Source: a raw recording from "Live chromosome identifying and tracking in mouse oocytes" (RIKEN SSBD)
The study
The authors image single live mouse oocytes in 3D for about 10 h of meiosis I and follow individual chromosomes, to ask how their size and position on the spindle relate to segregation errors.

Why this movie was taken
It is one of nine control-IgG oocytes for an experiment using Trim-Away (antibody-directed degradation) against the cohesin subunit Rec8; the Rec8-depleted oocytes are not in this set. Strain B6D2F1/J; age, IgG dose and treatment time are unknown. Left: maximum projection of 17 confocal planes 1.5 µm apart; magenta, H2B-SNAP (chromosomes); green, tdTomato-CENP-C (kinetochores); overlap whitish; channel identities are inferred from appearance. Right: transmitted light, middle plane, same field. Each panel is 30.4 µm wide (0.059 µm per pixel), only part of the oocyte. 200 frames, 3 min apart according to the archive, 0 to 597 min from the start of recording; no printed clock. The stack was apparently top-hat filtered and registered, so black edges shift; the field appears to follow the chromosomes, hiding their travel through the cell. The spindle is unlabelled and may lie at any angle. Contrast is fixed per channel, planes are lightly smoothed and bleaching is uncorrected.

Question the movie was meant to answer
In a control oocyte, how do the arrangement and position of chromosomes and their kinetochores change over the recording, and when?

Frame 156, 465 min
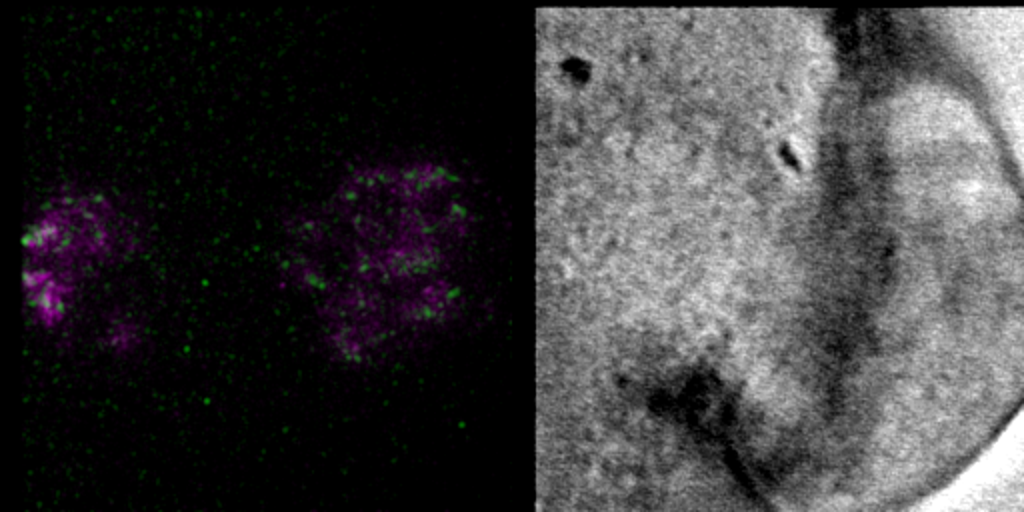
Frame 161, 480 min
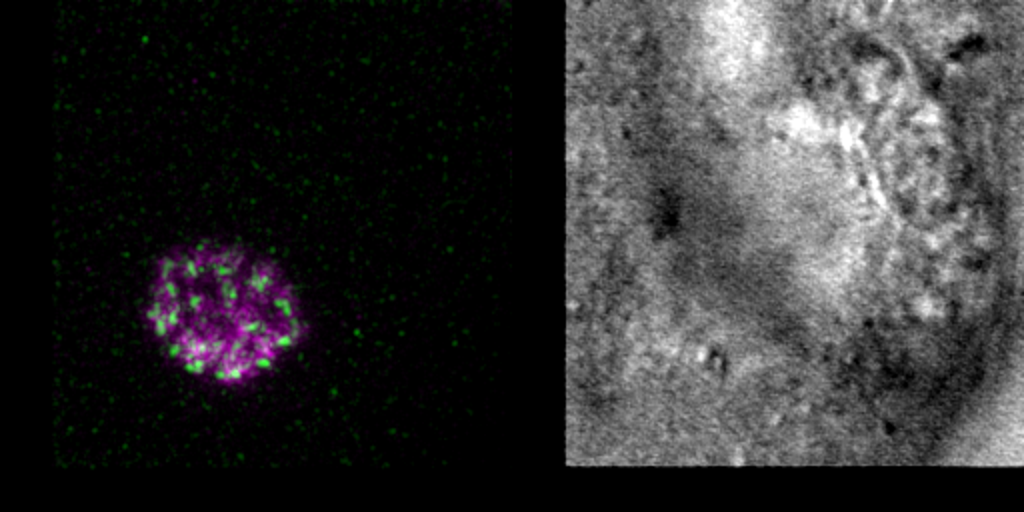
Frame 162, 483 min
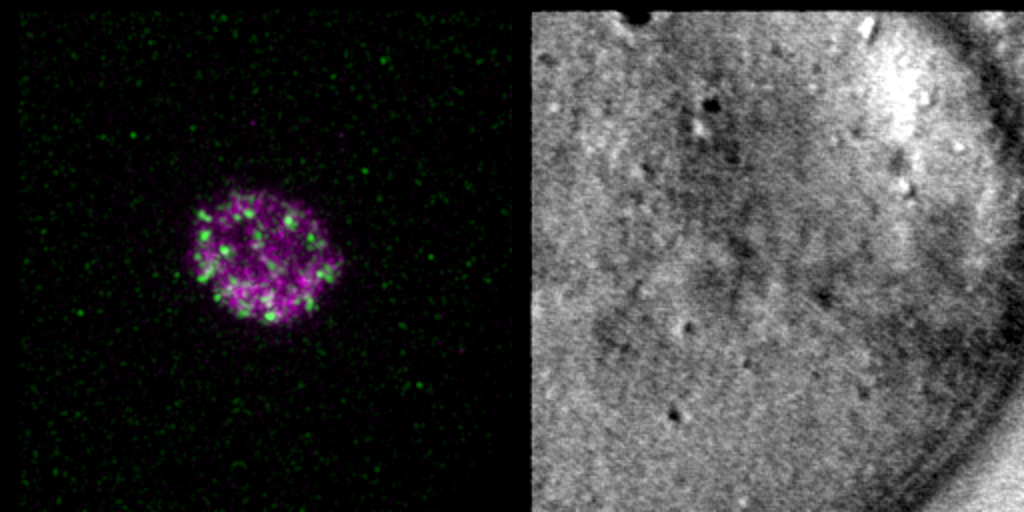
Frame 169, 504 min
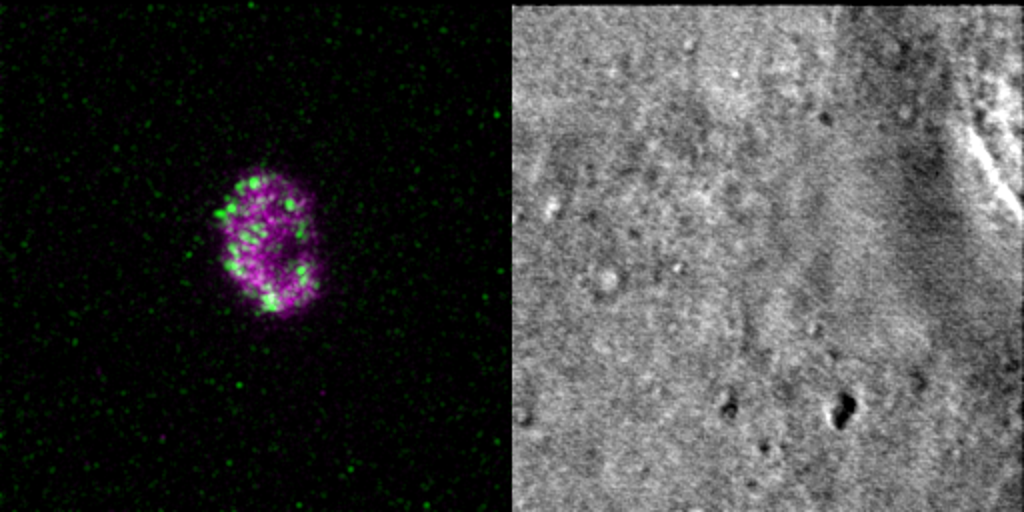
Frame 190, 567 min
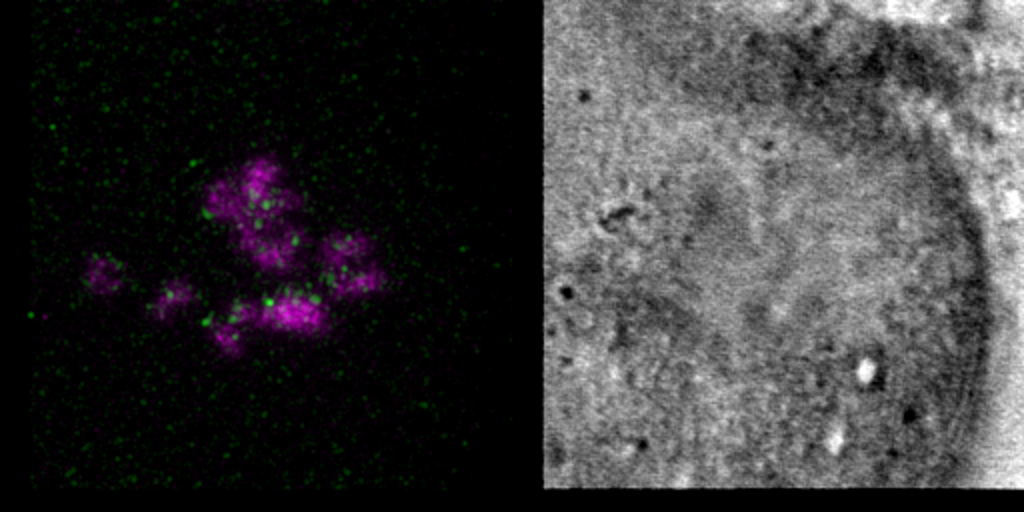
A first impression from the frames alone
CENP-C falls by about half within about 15 min, before the meiosis II chromosomes scatter. The notes measure CENP-C falling by half between 516 and 531 min while H2B-SNAP barely changes and the set is still one plate. The close-ups agree: dense bright foci at 504-510 min are fewer and weaker at 528 min. Bleaching should be gradual. The notes report a similar drop in two other control oocytes, so it may be a programmed change, such as partial CENP-C release or remodelling when sister kinetochores change from acting together to acting separately. Declustering of overlapping foci, or movement in depth, could mimic it.

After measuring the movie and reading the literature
Extra CENP-C leaves chromosomes as meiosis II begins
In all four control mouse oocytes examined, the tagged centromere protein CENP-C on the chromosomes roughly doubled after the first meiotic division and fell back within 12-27 minutes, about 75-81 minutes after the chromosomes parted, before they scattered for the second division; the cause was not tested.

Not tested, and needed: raw 3D sums, endogenous CENP-C, and any CDK1 perturbation. What follows rests on projections of an expressed reporter in 4 of the nine control oocytes.

The first reader saw CENP-C halve on the retained chromosomes before they scattered for meiosis II. The pixels agree. Between frames 173 and 178 (15 min) the CENP-C sum fell from 693k to 327k while H2B changed by 4% and background stayed flat; the loss is plain by eye.

The longer trace changes its meaning. CENP-C had first risen, to about twice its metaphase I amount per chromosome set, and the fall took it back to about that amount. The oocyte is therefore shedding an extra pool gained in interkinesis, not half of its meiotic pool. All 4 of 4 oocytes show a 1.8 to 2.1-fold gain and a half-fall 75-81 min after anaphase I, with CENP-C ending at 0.49-0.56 of plateau and H2B at 0.84-1.01.

Could the projection make this? Folding real metaphase I pixels into the interkinesis area yields 0.83-1.09 of the signal, against 1.84-2.04 observed, and a synthetic test detects a true doubling. Bleaching cannot raise a signal. Splitting of sister kinetochores leaves 0.64-0.83 of it, so it could contribute but not account for the fall. Depth is not wholly excluded: H2B also dropped 13-16% in two oocytes.

Several measurements limit the claim. The mass began lengthening when only 19-25% of the fall was done in two oocytes, including this one, and 58-89% in the others; the fall precedes break-up, not every shape change. Most of the rise coincides with compaction, and a rise in still-spread sets is clear in only 2 of 4. The gain is larger away from foci (3-5-fold) than at foci (1.4-1.8-fold), and foci end at 0.73-0.98 of their metaphase I value. Related work expresses the reporter from injected mRNA, so excess protein may create part of the haze.

The mechanism is inference: more binding when CDK1 is low, release when it returns. A CDK1 trough is reported there, but in chicken cells CDK1 strengthens CENP-C binding to CENP-A nucleosomes, the opposite sign. A timed release is supported; a link to sister kinetochores separating is not shown.

The nearest paper opened (PMC8942963) shows cell-cycle-dependent CENP-C mobility, not amount. No paper found reports this gain and loss, but the source paper could not be read.

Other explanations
1. Bleaching: cannot raise the signal two-fold, nor drop it abruptly at flat background. About 0.02.
2. Depth or focus: H2B is 0.98 and 1.01 across the fall in main and 1_L1, but 0.84 and 0.87 in L9 and 2_L1, so depth may contribute there; the ratio still falls in all four. tdTomato may be more depth-sensitive than the H2B dye. About 0.05.
3. Compaction and projection: folding real metaphase I pixels of half a plate into the interkinesis area gives 0.83-0.89 (max) or 1.07-1.09 (sum) of the starting signal, against 1.84-2.04 observed, 4 of 4 movies. A synthetic test gives 0.97-1.03 for compaction and 2.2-2.5 for doubled foci, so it detects a true doubling. Against me: most of the rise coincides with compaction; a rise while sets were still spread is clear in only 2 of 4 (2_L1 0.31 to 0.39-0.44; L9 0.34 to 0.41; not main or 1_L1). Signal lost below the display black level cannot be recovered, so a small part may be this. About 0.06.
4. Sister kinetochores separating into dimmer foci: simulated remaining signal 0.74-0.83 in a plate and down to 0.64 once scattered, against 0.49-0.56 observed; it does not explain the rise. A possible contributor; 0.08 as main cause.
5. True centromere loading in a G1-like window, then unloading: fits the foci, not the larger rise away from them. About 0.15.
6. Non-specific chromatin binding of over-expressed CENP-C: fits the haze; cannot be separated from the best explanation here. About 0.24.

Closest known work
Nearest: PMC8942963 (opened), FRAP in chicken DT40 cells: CENP-C mobile in interphase, immobile in mitosis, with CDK1-dependent change of binding. Same: binding depends on cell-cycle state. Differs: mobility and not amount, mitotic cells, opposite sign for CDK1. Left as new: a transient doubling and abrupt loss of chromosome-associated CENP-C between the two divisions of a mouse oocyte.
PMC13679647 (opened in part): exogenous CENP-C in mouse oocytes, CENP-B-dependent recruitment without CENP-A; passages read do not follow amount from anaphase I to meiosis II.
PMC2652116 (opened in part): mouse spermatocytes, other centromere proteins leave at the end of meiosis I and reload in interkinesis; opposite direction, male, not CENP-C.
PMC3531500 and PMC13317442 (opened in part): Drosophila male meiosis; no interkinesis gain and loss of CENP-C in passages read.
PMC12436617 (opened in part): CDK1 trough at meiosis I exit in mouse oocytes; not CENP-C.
PMC5839545 (not opened): CENP-C complexes in human interphase nucleoplasm away from centromeres.

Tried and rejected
Background or detector change: none. Compaction: rejected as main cause by synthetic and real-pixel tests. Sister splitting: too small alone. 'Fall clearly precedes lengthening' from my first draft: withdrawn as a general claim, true by length in 2 of 4 (58% and 89% done), false in main and L9 (25% and 19%). Top-20 focus height as sole measure: rejected, unequal numbers of foci and clipping; replaced by top 20 per set. Polar-body set as control: not conclusive, often partly out of field; both sets are at 0.34 and 0.41 in main frame 157. Raw 3D sums and Rec8-depleted oocytes: not available. One last literature search was refused, so the search for prior reports is limited.

